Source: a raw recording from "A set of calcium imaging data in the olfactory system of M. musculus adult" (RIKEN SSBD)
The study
In vivo two-photon GCaMP imaging (Olympus FV1000) at several stages of the adult mouse olfactory system, comparing activity during nasal airflow (natural breathing, artificial sniffing or continuous flow) and during odors at several dilutions.

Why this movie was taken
It is one recording of many, not chosen for what it shows, so it may be uneventful. It films mitral/tufted cells (dendrites in glomeruli, inferred) in the olfactory bulb of a living, tracheotomized mouse. The indicator is GCaMP3 (brighter when calcium rises). The odor is valeraldehyde 1:100 (inferred from the file label) for 12 s; onset near 55 s is inferred from other trials of the series, not recorded. Artificial sniffing is about one cycle per 0.6 s (inferred). Both panels show the same 509 x 24 µm strip, 0.66 µm per pixel. Top: fluorescence in gray. Bottom: dF/F against the mean of 48-53 s; black no change, red to yellow to white increases, blue to cyan decreases. The 264 frames, each the mean of 3 scans, are 0.106 s apart and cover 48.0-75.9 s of an 81 s recording. The dF/F is blurred (4 µm), and motion, bleaching and detector offset are not corrected.

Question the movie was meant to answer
Does calcium in mitral/tufted cells change during sniffing and odor exposure, and if so where, when and in which direction?

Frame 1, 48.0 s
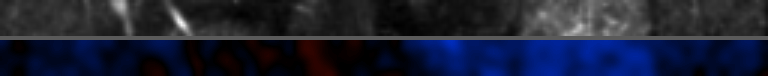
The strip crosses the input layer of the olfactory bulb, where mitral and tufted cells send apical dendrites into glomeruli. Each glomerulus gathers axons from sensory neurons expressing one odorant receptor, and those axons excite the tufts with glutamate. Local interneurons shape the result, so a glomerulus can be driven or suppressed. Airflow delivers odor in pulses and can itself stimulate sensory neurons mechanically, so mitral/tufted calcium may follow each sniff even in clean air. The trial asks how valeraldehyde, probably arriving near 55 s, changes that activity, and whether neighbouring glomeruli respond alike.

GCaMP3 outlines one dense, roughly 85 µm patch of tangled processes, the size of a glomerulus and probably a tuft of mitral/tufted dendrites. Two bright, thin processes at the other end are probably dendritic shafts, and dimmer neuropil lies between. The cells are in their pre-odor state, with calcium in the bright glomerulus and the dim tissue beside it modestly below the 48–53 s average, while the area around the shafts sits near it. That average includes any sniff-driven activity, so the deficit need not mean inhibition: it could be a trough between sniffs or a slow drift, which one frame cannot separate.

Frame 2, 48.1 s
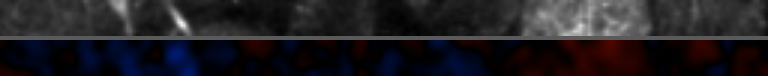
The glomerular tuft swings from modestly below its pre-odor average to slightly above it within about 0.1 s (roughly -13% to +4%), and the dim tissue beside it returns to near average. A change this quick makes slow drift, which I offered earlier, an unlikely cause of the first deficit.

One possible source is a sniff: inhaled air could make the sensory axons release glutamate together, depolarizing the tuft and letting calcium in through NMDA receptors and voltage-gated channels. GCaMP3 can follow such a step: once calcium is high its rise half-time is about 35 ms in vitro (PMC4630588), so most of a rise can fit between two frames. The tissue around the thin shafts dips slightly at the same moment, which could be a small breathing or pulse shift moving narrow processes through the focal plane. With only two frames, flicker remains possible. A sniff-driven signal should return about every 0.6 s; this swing has not yet repeated.

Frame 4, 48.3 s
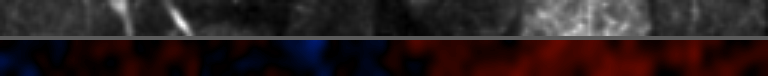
The glomerular tuft keeps gaining calcium, peaking near 48.2 s about 12% above its pre-odor average and slipping back only slightly by 48.3 s. The climb therefore took about 0.2 s, well within GCaMP3's reach, and a rise spread over successive frames makes simple flicker less likely.

The dim neuropil on both sides of the tuft rises with it, more weakly, while the tissue between it and the shafts stays near or below average and the shaft region edges up only late. Such a regional rise would fit a sniff in clean air, with sensory axons of several glomeruli releasing glutamate together and exciting mitral/tufted dendrites. The flanking rise may be their own neuropil or partly out-of-focus light from the tuft. The tuft's fine texture stays the same as it brightens, so a large change of focal plane is unlikely, though a small one is not excluded. A second peak near 48.8 s would support the sniff explanation.

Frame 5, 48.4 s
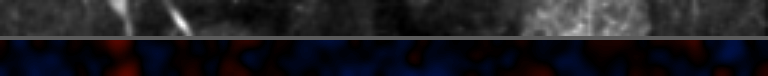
The glomerular tuft is coming down from its crest, from about 12% above its pre-odor average near 48.2 s through 8% to roughly baseline now, leaving a patchwork of slight gains and losses, and the flanking neuropil loses its rise with it. If this is calcium leaving the dendrites, pumps and exchangers are clearing it while GCaMP3 releases it. A fall spread over two frames is fast but possible for GCaMP3, whose decay half-time is roughly 0.1 s in vitro (PMC4630588), so the sniff reading stands.

The thinner shaft, the one farther from the tuft, moves the opposite way, brightening by about 5% in a narrow band along its length while most of the strip sits at or slightly below average. A calcium peak that comes later in this dendrite is possible, but a thin, bright process is also where a slight pulse- or breathing-driven shift in focus would show most. The tuft's texture stays in register sideways, so any such shift is probably in depth. The test near 48.8 s still stands.

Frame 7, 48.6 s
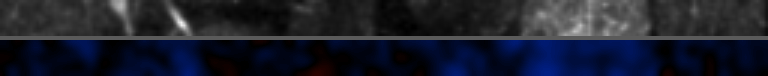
The glomerular tuft drops below its pre-odor average by 48.5 s and is still there at 48.6 s, with the deficit, about 8-9%, spread across nearly its whole width. The low state seen at 48.0 s has therefore returned about 0.5–0.6 s later, close to one artificial sniff. The tuft's decline, from its peak near 48.2 s, took about 0.3 s, a pace GCaMP3 could plausibly follow.

If sniffs drive it, sensory axons would be releasing less glutamate between inhalations while the dendrites pump calcium out, perhaps helped by local inhibition. Neighbouring neuropil dips too, but the far flank is mostly back near average by 48.6 s. The thinner shaft loses its brief brightening and the thicker one dips by about 6%, each a little behind the tuft. They could be dendrites whose calcium follows the same sniff later, or narrow processes carried through focus. Rhythmic breathing movement could also mimic the tuft's cycle, so a renewed rise near 48.8 s would show rhythm, not prove its source.

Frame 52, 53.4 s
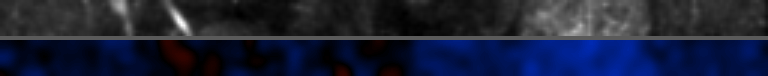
The tuft is still in its pre-odor rhythm, with no sustained gain or loss of calcium. The awaited second peak came at 48.7–48.9 s, and the cycle has repeated every 0.60 s since, swinging about 12% either side of the average; the latest runs from a trough at 52.8 s through a peak at 53.0–53.1 s to another trough at 53.4 s. That makes random flicker unlikely and matches the inferred sniff cycle. The swing has the same sign and nearly the same fraction throughout the tuft and changes strength at its border, with no matching sideways shift, so airflow-evoked glutamate release fits better than movement. In other work, airflow alone excites sensory axons in about half of glomeruli (PMC13116878). Because the mouse breathes through its trachea, lung breathing is separate from nasal airflow, though depth movement at a similar rate is not excluded.

The adjacent neuropil cycles with the tuft, the tissue farther toward the shafts hardly at all, and both shafts about 0.1 s late. The thicker shaft also starts to depart from the rest: from about 52.4 s its troughs no longer fall below average and its crests reach about 9%, while tuft and thinner shaft hold level. This is before the odor, so it is probably firing in that one dendrite, or a very local focus change.

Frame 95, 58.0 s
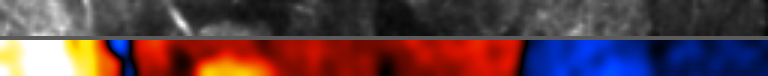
The glomeruli have split into driven and suppressed groups, which fits valeraldehyde arriving near 55 s. Excitation starts at 55.2 s and builds sniff by sniff. Dense neuropil at the shaft end, beyond the thinner shaft, doubles its fluorescence in the first 0.3 s and climbs again with the next sniff, toward the display's limit; a dome-shaped patch beside the thicker shaft follows the same steps, strongly rippled. I took this end for shafts and dim neuropil; it probably holds glomeruli that were dim at rest, whose receptors now bind the odor. Tissue from there to the tuft's edge rises moderately.

Suppression comes more slowly. The tuft's crests sink from slightly above baseline at 55.3–56.0 s to about 7% below at 57.8 s, with troughs near -21%, and the far flank falls with it, while the cycle continues. A change that stops at the glomerular border argues against uniform bleaching; interneuron-mediated inhibition recruited by the driven glomeruli is probable, though less sensory drive is possible. The thinner shaft still stands out at 56.0 s, then loses most of its contrast by 58 s, about a second after its neighbours were excited, as a silenced dendrite would. The thicker shaft, already brightening before the odor, peaks at 55.3–56.2 s and then gives up part of its gain; a local focus shift remains possible for both.

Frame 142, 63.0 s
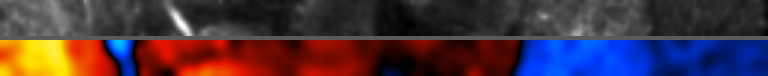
The glomeruli keep their split between driven and suppressed about 8 s into the probable odor period, but the driven ones are adapting unequally. The dense neuropil at the shaft end drops within about a second around 61.9 s, from roughly +110% to +75%, still far above baseline. The dome beside the thicker shaft declines only gently, its crests slipping from about +67% at 57.8 s to +57% at 62.6 s. Such unequal decline argues against uniform bleaching as the whole cause. Olfactory receptor adaptation or presynaptic inhibition of the sensory axons is probable, but the movie cannot distinguish them.

The rhythm continues at about 0.6 s in the tuft, the dome, the tissue between them and the dense neuropil, whose latest swing, from about +69% to +86%, is as large as the tuft's but later. Sniff-locked input therefore survives on the plateau. The tuft stays below baseline even at its 62.5 s peak and its troughs have sunk to about -28%, consistent with lasting inhibition, though some bleaching may add to it. The thinner shaft also stays dim, so a brief focus shift is unlikely. The thicker shaft takes another course, dipping to a minimum near 59 s and then regaining contrast, so the two dendrites are not following one shared movement.

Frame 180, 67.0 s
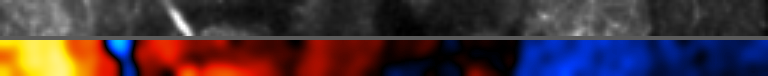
The glomeruli hold their split to about the expected end of valeraldehyde delivery, with no clear offset yet. The dense neuropil at the shaft end has partly rebounded, cresting near +100% at 65.7 s before easing, and still holds slightly more calcium in this cycle than at 63.0 s. The dome, by contrast, keeps adapting, its crests falling from about +57% to +39%, so adaptation is not one shared decline; receptor drive and presynaptic inhibition may balance differently in each glomerulus.

The tuft's suppression is easing. Its peaks climb from about 11% below the pre-odor average at 65.0 s to only 4% below at 66.8 s. Bleaching cannot reverse this way, so weakening inhibition or recovering sensory input is more likely, although a slow focus drift could contribute.

The rhythm is also staggered. The tuft jumps up between 66.6 and 66.7 s, the far flank follows at 66.8 s, and the dense neuropil crests near 66.9–67.0 s, about 0.17 s behind the tuft on average during the odor. Different sniff phases among glomeruli are known from other work, and such lags fit a single shared movement poorly; much of the neuropil's delay could instead be slow calcium clearance in strongly driven dendrites. The thinner shaft remains nearly invisible.

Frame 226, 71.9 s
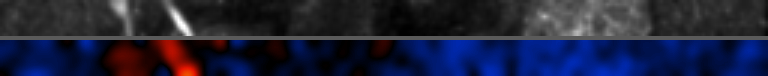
The glomeruli have lost their odor split, which fits valeraldehyde leaving near 67 s. Calcium in the dense neuropil at the shaft end falls from about +90% at 66.9 s to +24% by 67.6 s and reaches baseline near 68.5 s; the dome is already there by 67.6 s. With odor gone, the sensory axons would release less glutamate and the dendrites could pump calcium out. Both now sit about 5% low through the cycle, perhaps from lingering inhibition or bleaching.

The tuft is only partly released from suppression. Its crests reach baseline by 67.3 s and slightly exceed it from 67.9 s, but its troughs stay near -20%, deeper than before odor, so its average is still about 8% low. The quick rise of the crests supports odor-linked inhibition, while the persistent rhythm shows that the cycle needs no odor.

The thinner shaft, nearly invisible at 67.0 s, starts to reappear near 68.4 s and is fully back by about 71.4 s. A delayed return after the odor suggests that its cell was silenced and is resuming firing, although a reversible local displacement remains possible. The thicker shaft stays about 15% above baseline with little cycling, a state it began to enter before the odor, so the gain need not be an odor effect; sustained firing or a local change in focus could explain it.

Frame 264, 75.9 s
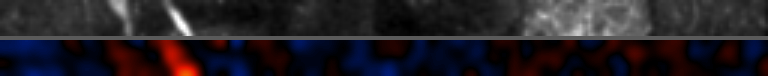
The glomeruli are back in an airflow-paced state about 9 s after valeraldehyde probably ended, but not quite at their pre-odor level. The tuft falls from slightly above baseline at 75.3 s to a deep trough at 75.6 s, then regains its small peak by 75.8–75.9 s. Sniff-driven glutamate from sensory axons, alternating with calcium clearance, remains the likeliest cause, though rhythmic movement is not excluded. The swing is as large as before the odor, yet the whole cycle sits about 7% lower: crests reach only about +3% against +10% earlier, and troughs about -20% against -13%. Residual inhibition, reduced sensory drive or bleaching could each leave that deficit.

The dense neuropil at the shaft end, driven hardest by odor, also sits about 5% low with only a weak cycle, whereas the far flank has climbed back close to baseline. The thinner shaft loses its small gain near 75.6–75.7 s and regains it, roughly in step with the tuft.

The thicker shaft stays about 15% above baseline all cycle. Such persistence makes calcium left over from the odor unlikely; it would need continued firing, otherwise a lasting local change in focal depth explains it.

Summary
Each glomerulus collects sensory axons carrying one odorant receptor. Their glutamate excites mitral/tufted dendrites, and local interneurons can inhibit this input or the dendrites themselves. Before odor the large tuft's calcium cycles every 0.60 s by about 12% either side of its mean, probably paced by artificial sniffs. Odor excitation starts at 55.2 s: the dense neuropil at the shaft end doubles its fluorescence in the first sniff, climbs again with the next, and stays highest from about 56 to 59 s. It drops around 61.9 s, partly rebounds by 65.7 s, falls from about 67 s and reaches baseline near 68.5 s. The response lasts about 12 s, matching the inferred odor pulse. The tuft and its far flank sink more slowly over several sniffs, and the thinner shaft fades between about 56.4 and 58 s. The tuft's crests regain baseline at 67.3 s, but its cycle stays about 7% below the pre-odor level to the end. The thinner shaft returns between 68.4 and 71.4 s.

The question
Largely yes for odor. Calcium rises in the shaft-end neuropil, the dome and the tissue up to the tuft's edge, and falls in the tuft, its far flank and probably the thinner shaft, within about 55.2–67.5 s. Three further trials of the same field repeat these directions and timings. For sniffing, the tuft cycles at 0.60 s before, during and after odor. The swing is even across the tuft, changes strength at its border and has no matching sideways shift, and the dense neuropil lags by about 0.17 s during odor. This favors neural activity over movement, but no sniff trace or airflow-off period is shown, so depth movement is not excluded. The odor's identity and timing are inferred.

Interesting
First, the driven neuropil loses about a third of its gain within a second around 61.9 s, then partly rebounds. The other trials decline more gradually at that time, so the drop is probably a feature of this trial, such as a change in odor flow or a shift in presynaptic inhibition. The ripple in raw fluorescence is about as large before the drop as after it; it looks clearer later because the early plateau approaches the display's limit. An odor-concentration monitor and lower dilutions would test the cause.

Second, the thinner shaft nearly disappears during odor beside strongly driven neuropil, then returns, and does so in all four trials. The thicker shaft fades in the same way in the other three trials. Here it brightens from about 52.4 s, before odor, only dips near 59 s and stays about 15% high. Its survival in the same strip makes one shared displacement an unlikely reason for the thinner shaft's loss, so silenced mitral/tufted cells, one of which escaped suppression in this trial, are probable. Local movement is still possible. A calcium-independent red label, a z-stack and tracing to each glomerulus would separate these.

Third, the tuft keeps its rhythm while suppressed, with the swing reduced by about a quarter, so inhibition may lower its baseline without blocking sniff input. This is likely but unproven. Recording sniff pressure, stopping the airflow, and locally blocking GABA receptors while imaging sensory axon terminals would test it.

